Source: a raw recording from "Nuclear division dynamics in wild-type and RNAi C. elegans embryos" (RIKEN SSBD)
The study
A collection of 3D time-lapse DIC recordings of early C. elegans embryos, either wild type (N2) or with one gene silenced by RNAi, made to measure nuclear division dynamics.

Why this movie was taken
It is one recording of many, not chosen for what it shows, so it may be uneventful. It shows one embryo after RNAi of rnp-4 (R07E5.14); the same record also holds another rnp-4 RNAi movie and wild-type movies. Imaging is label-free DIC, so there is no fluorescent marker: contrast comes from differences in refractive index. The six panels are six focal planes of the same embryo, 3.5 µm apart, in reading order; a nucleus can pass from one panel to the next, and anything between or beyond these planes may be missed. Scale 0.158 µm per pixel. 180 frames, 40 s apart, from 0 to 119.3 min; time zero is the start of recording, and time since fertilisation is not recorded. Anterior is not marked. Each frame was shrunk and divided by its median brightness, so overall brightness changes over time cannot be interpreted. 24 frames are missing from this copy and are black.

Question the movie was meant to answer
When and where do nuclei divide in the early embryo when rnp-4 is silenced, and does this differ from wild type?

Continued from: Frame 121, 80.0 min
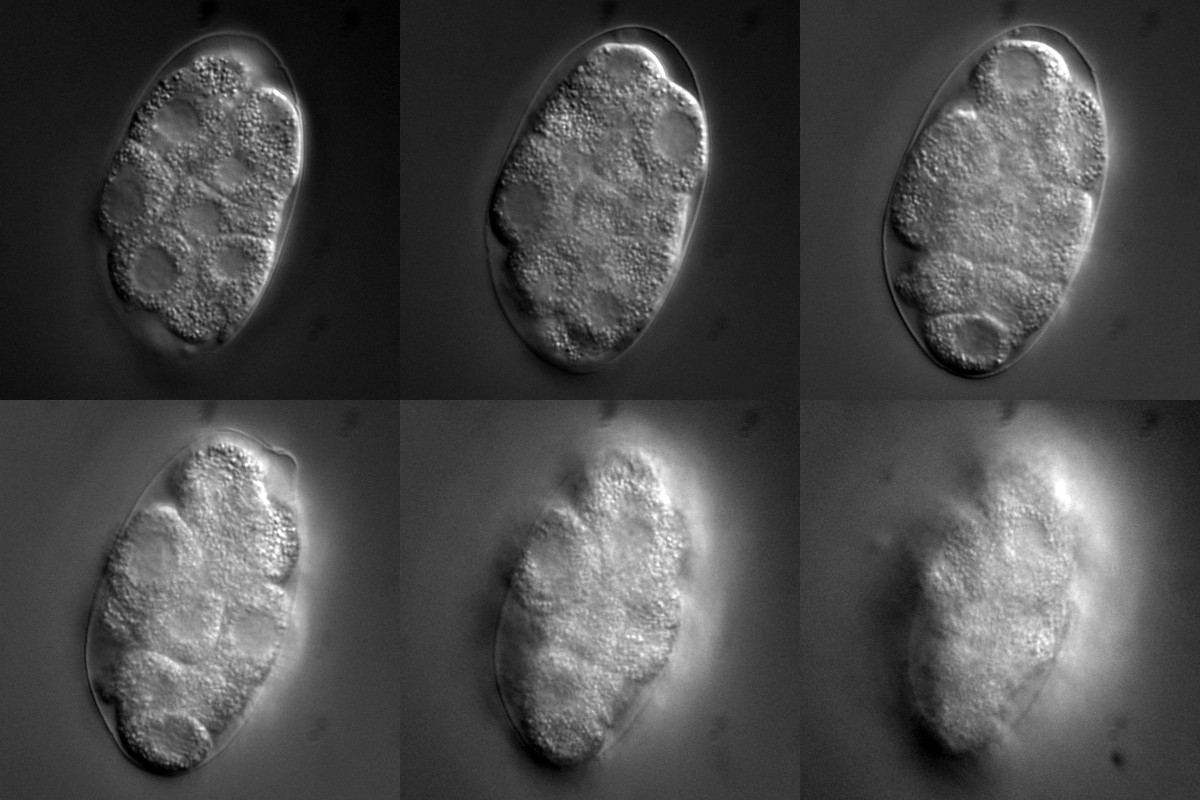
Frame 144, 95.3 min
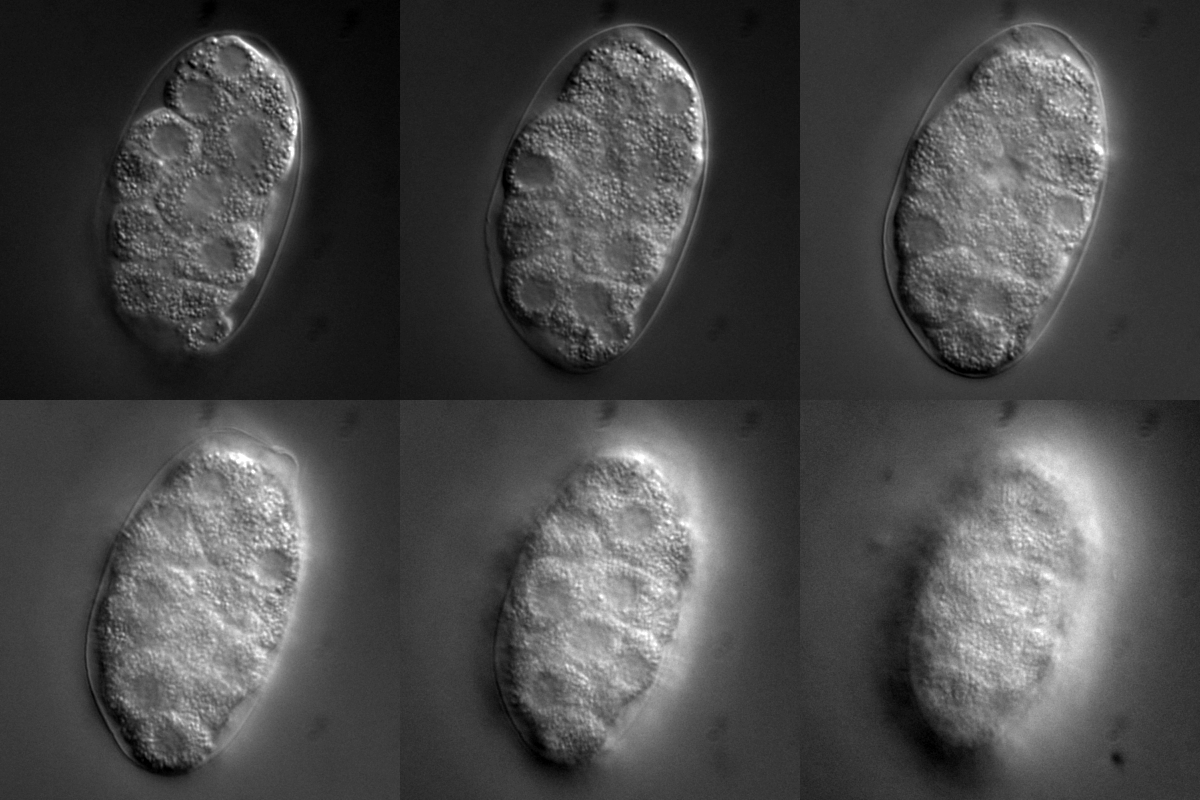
The AB lineage has gone through another near-synchronous division round, and P3 has probably produced D and P4, bringing the embryo to roughly the mid-twenties in cells. Most anterior and lateral nuclei were fading by 82.6 min. Small bulges and clefts had appeared by 84–85, and smaller nuclei had re-formed within new boundaries by 88–90 min. Three nuclei in the shallowest plane and a fourth just behind and deeper stayed outlined through this wave. Followed from their births, they belong to the two MS daughters in front and the two E daughters behind, all on a slower clock than AB.

P3's nucleus was sharp until 83.3 min and its outline was flattening at 84.0. By 84.6–85.3 a small, rounded cell occupied the shallow posterior tip, while another, disc-bearing by 90, lies there several planes deeper. This suggests division through depth at about 84–85 min. The smaller, shallow cell is more likely P4, but this is a guess.

At 95.3 min the rear MS nucleus is blurred and the front one elongated, perhaps entering mitosis, while both E nuclei stay outlined. In wild type, gastrulation starts near this stage with Ea and Ep ingressing, but no ingression is convincing here. Lineage-specific timing therefore still persists after rnp-4 RNAi.

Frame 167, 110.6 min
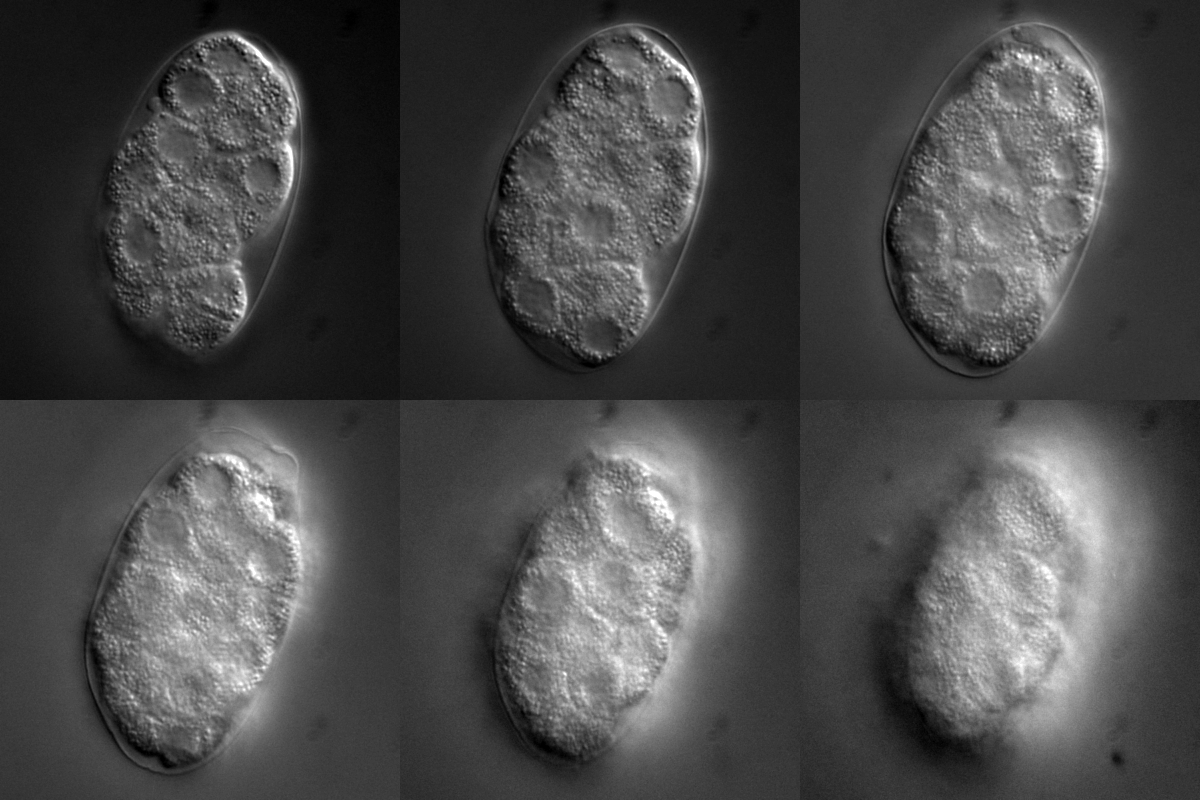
Gastrulation has probably begun. Ea's large, outlined nucleus stayed intact from 95.3 min while moving gradually about 6 µm from the ventral surface towards mid-embryo and about one plane deeper. Ep's nucleus just behind it also settled deeper, so the two now lie in tandem in the middle planes. A ventral cleft, opening by about 97 min, broadened beside them. In wild type, gastrulation begins at the 26-cell stage as actomyosin contracts the outer surfaces of Ea and Ep [PMC10081768], and neighbours then cover them; that probably operates here, but closure is not visible, and nuclear migration alone remains possible.

The two posterior-tip cells shifted too: the shallow one, the likelier P4, moved forward to the cleft's rear edge, and the deep one's nucleus rose about two planes.

The two MS nuclei further forward were lost by about 98 min, and smaller ones occupied their region by 102.6, so the MS daughters have divided ahead of E. The cleft opened as they did so; rounding of these cells may therefore contribute to it. Anterior AB nuclei have mostly enlarged and stay outlined, so no new synchronous AB round is convincing. E-lineage delay and ingression therefore appear to survive rnp-4 RNAi.

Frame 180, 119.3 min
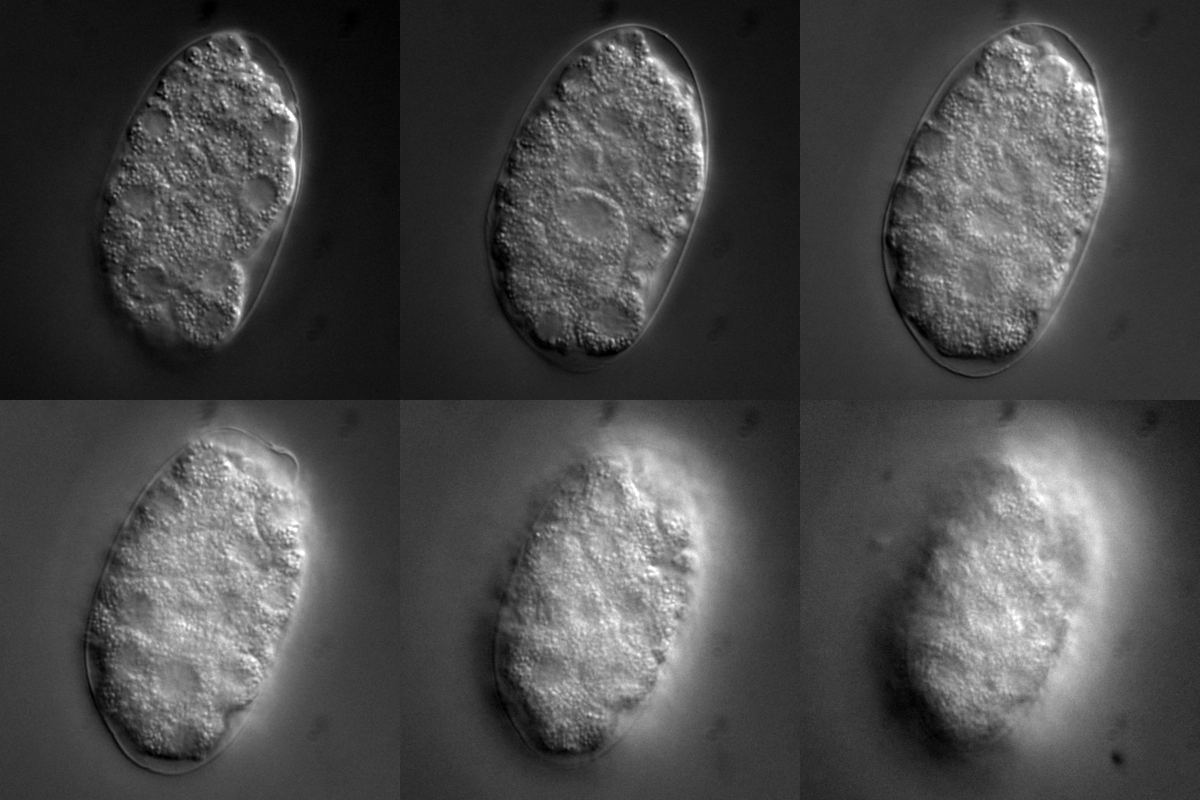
The AB lineage has gone through another near-synchronous division round, taking the embryo probably from the mid-twenties into the forties of cells. Anterior and lateral nuclei began fading by 113.3 min; clefts and bulging cells dominated at 114.6, and smaller nuclei were returning by 116.6. This wave came about 30 min after the last, against about 20 min before that, so AB cycles are lengthening, as in wild type.

Both E nuclei outlasted the AB wave. The front one, Ea's, grew large and sharply outlined. It gained no focal depth and is clearest in the second plane, but its centre moved about 2 µm farther from the ventral side, so inward movement slowed rather than stopped. The rear one shifted about one plane deeper. The ventral cleft narrowed and became shallower, as if neighbours were covering the E cells. This favours ingression, but full closure is not seen. One ventral nucleus, probably MS-derived, and the shallow posterior-tip cell, the likelier P4, also stayed undivided.

At the recording's end, division order and lineage-specific timing look broadly wild-type after rnp-4 RNAi. Knockdown strength is unknown.

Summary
The zygote uses cortical actomyosin to polarise, microtubules to gather and place its pronuclei, and spindle displacement to divide unequally. Cortical lobes at 0 min relaxed, leaving a deep pseudocleavage furrow until 8.7 min. The pronuclei met posteriorly by 10.0 min, centred and rotated together. Their envelopes broke down between 12.0 and 14.0 min, and cytokinesis began at 16.0–16.7 min, giving a larger AB and a smaller P1.

AB furrowed by 32.0 min and P1 at 34.7, forming a rhomboid of four cells by 35.3. ABa furrowed at 46.7 min with ABp probably alongside it, EMS by 52.0, and P2 between 54.0 and 56.7. Later AB rounds ran at about 62–65, 82–90 and 113–117 min, separated by about 20 and then 30 min. In each, nuclei disappeared, cells rounded and cleaved, and smaller nuclei re-formed. Posterior lineages kept slower clocks: MS and E divided at about 71–73 min, C probably at 74–77, P3 at about 84–85 and MS's daughters at about 98. Ea and Ep stayed undivided and shifted inward from 95.3 min, suggesting gastrulation.

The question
This movie answers most of it. Early divisions are well placed: along the anterior–posterior axis and displaced posteriorly at 16.7 min, transverse but tilted in AB at 32.0, anterior–posterior in P1 at 34.0–35.3 and in EMS at 50–52. P1 furrowed about 3 min after AB, against roughly 2 min in wild type. The AB-first, then EMS, then P2 order and the later AB-first rounds resemble wild type, so no gross rnp-4 RNAi defect is evident.

The pace may differ. From the zygote's furrow to AB's took about 15 min here, and AB's to ABa's another 15. The other rnp-4 RNAi embryo gave about the same, while four wild-type embryos took about 13–14 min for each step. Both cycles stretch by a similar 10–15%, with order kept, which a cooler stage would also produce; the file names suggest the wild-type films were made years earlier, temperature is not recorded, and only two RNAi embryos were compared. A real slowing is therefore possible but unproven. ABp's exact division time, and some identities after about 80 min, stay uncertain owing to missing frames, unresolved chromosomes and nuclei between planes.

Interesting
1. The zygote's cortex was strongly contractile: it split into lobes at 0 min, then furrowed deeply until 8.7 min. This could mean raised actomyosin activity or normal variation. The other rnp-4 RNAi embryo's furrow looked shallower and mostly one-sided, and the wild-type films begin too late to show this phase. The contractions are clear; an RNAi effect is only a guess. Test: compare furrow depth blind across RNAi and control embryos, then image myosin (NMY-2::GFP).

2. ABa's daughters exchanged positions between 52 and 60 min, the ventral one reversing its earlier posterior spread. This could be chiral cortical flow, which skews the ABa and ABp divisions in wild type [PMC7394549], or simple packing. The movement is fairly certain, its cause and handedness are not. Test: membrane and myosin markers with known orientation, plus partial inhibition of contractility.

3. Ea's nucleus at 119.3 min is much wider than nearby AB nuclei, and its inward movement had slowed. Prolonged interphase growth could explain its size, and slow ingression its position. Size is clear; identity rests on following it from E's division and is fairly sure. Test: an end-1 or end-3 reporter with a histone marker, measuring nuclear volume and depth against wild type.

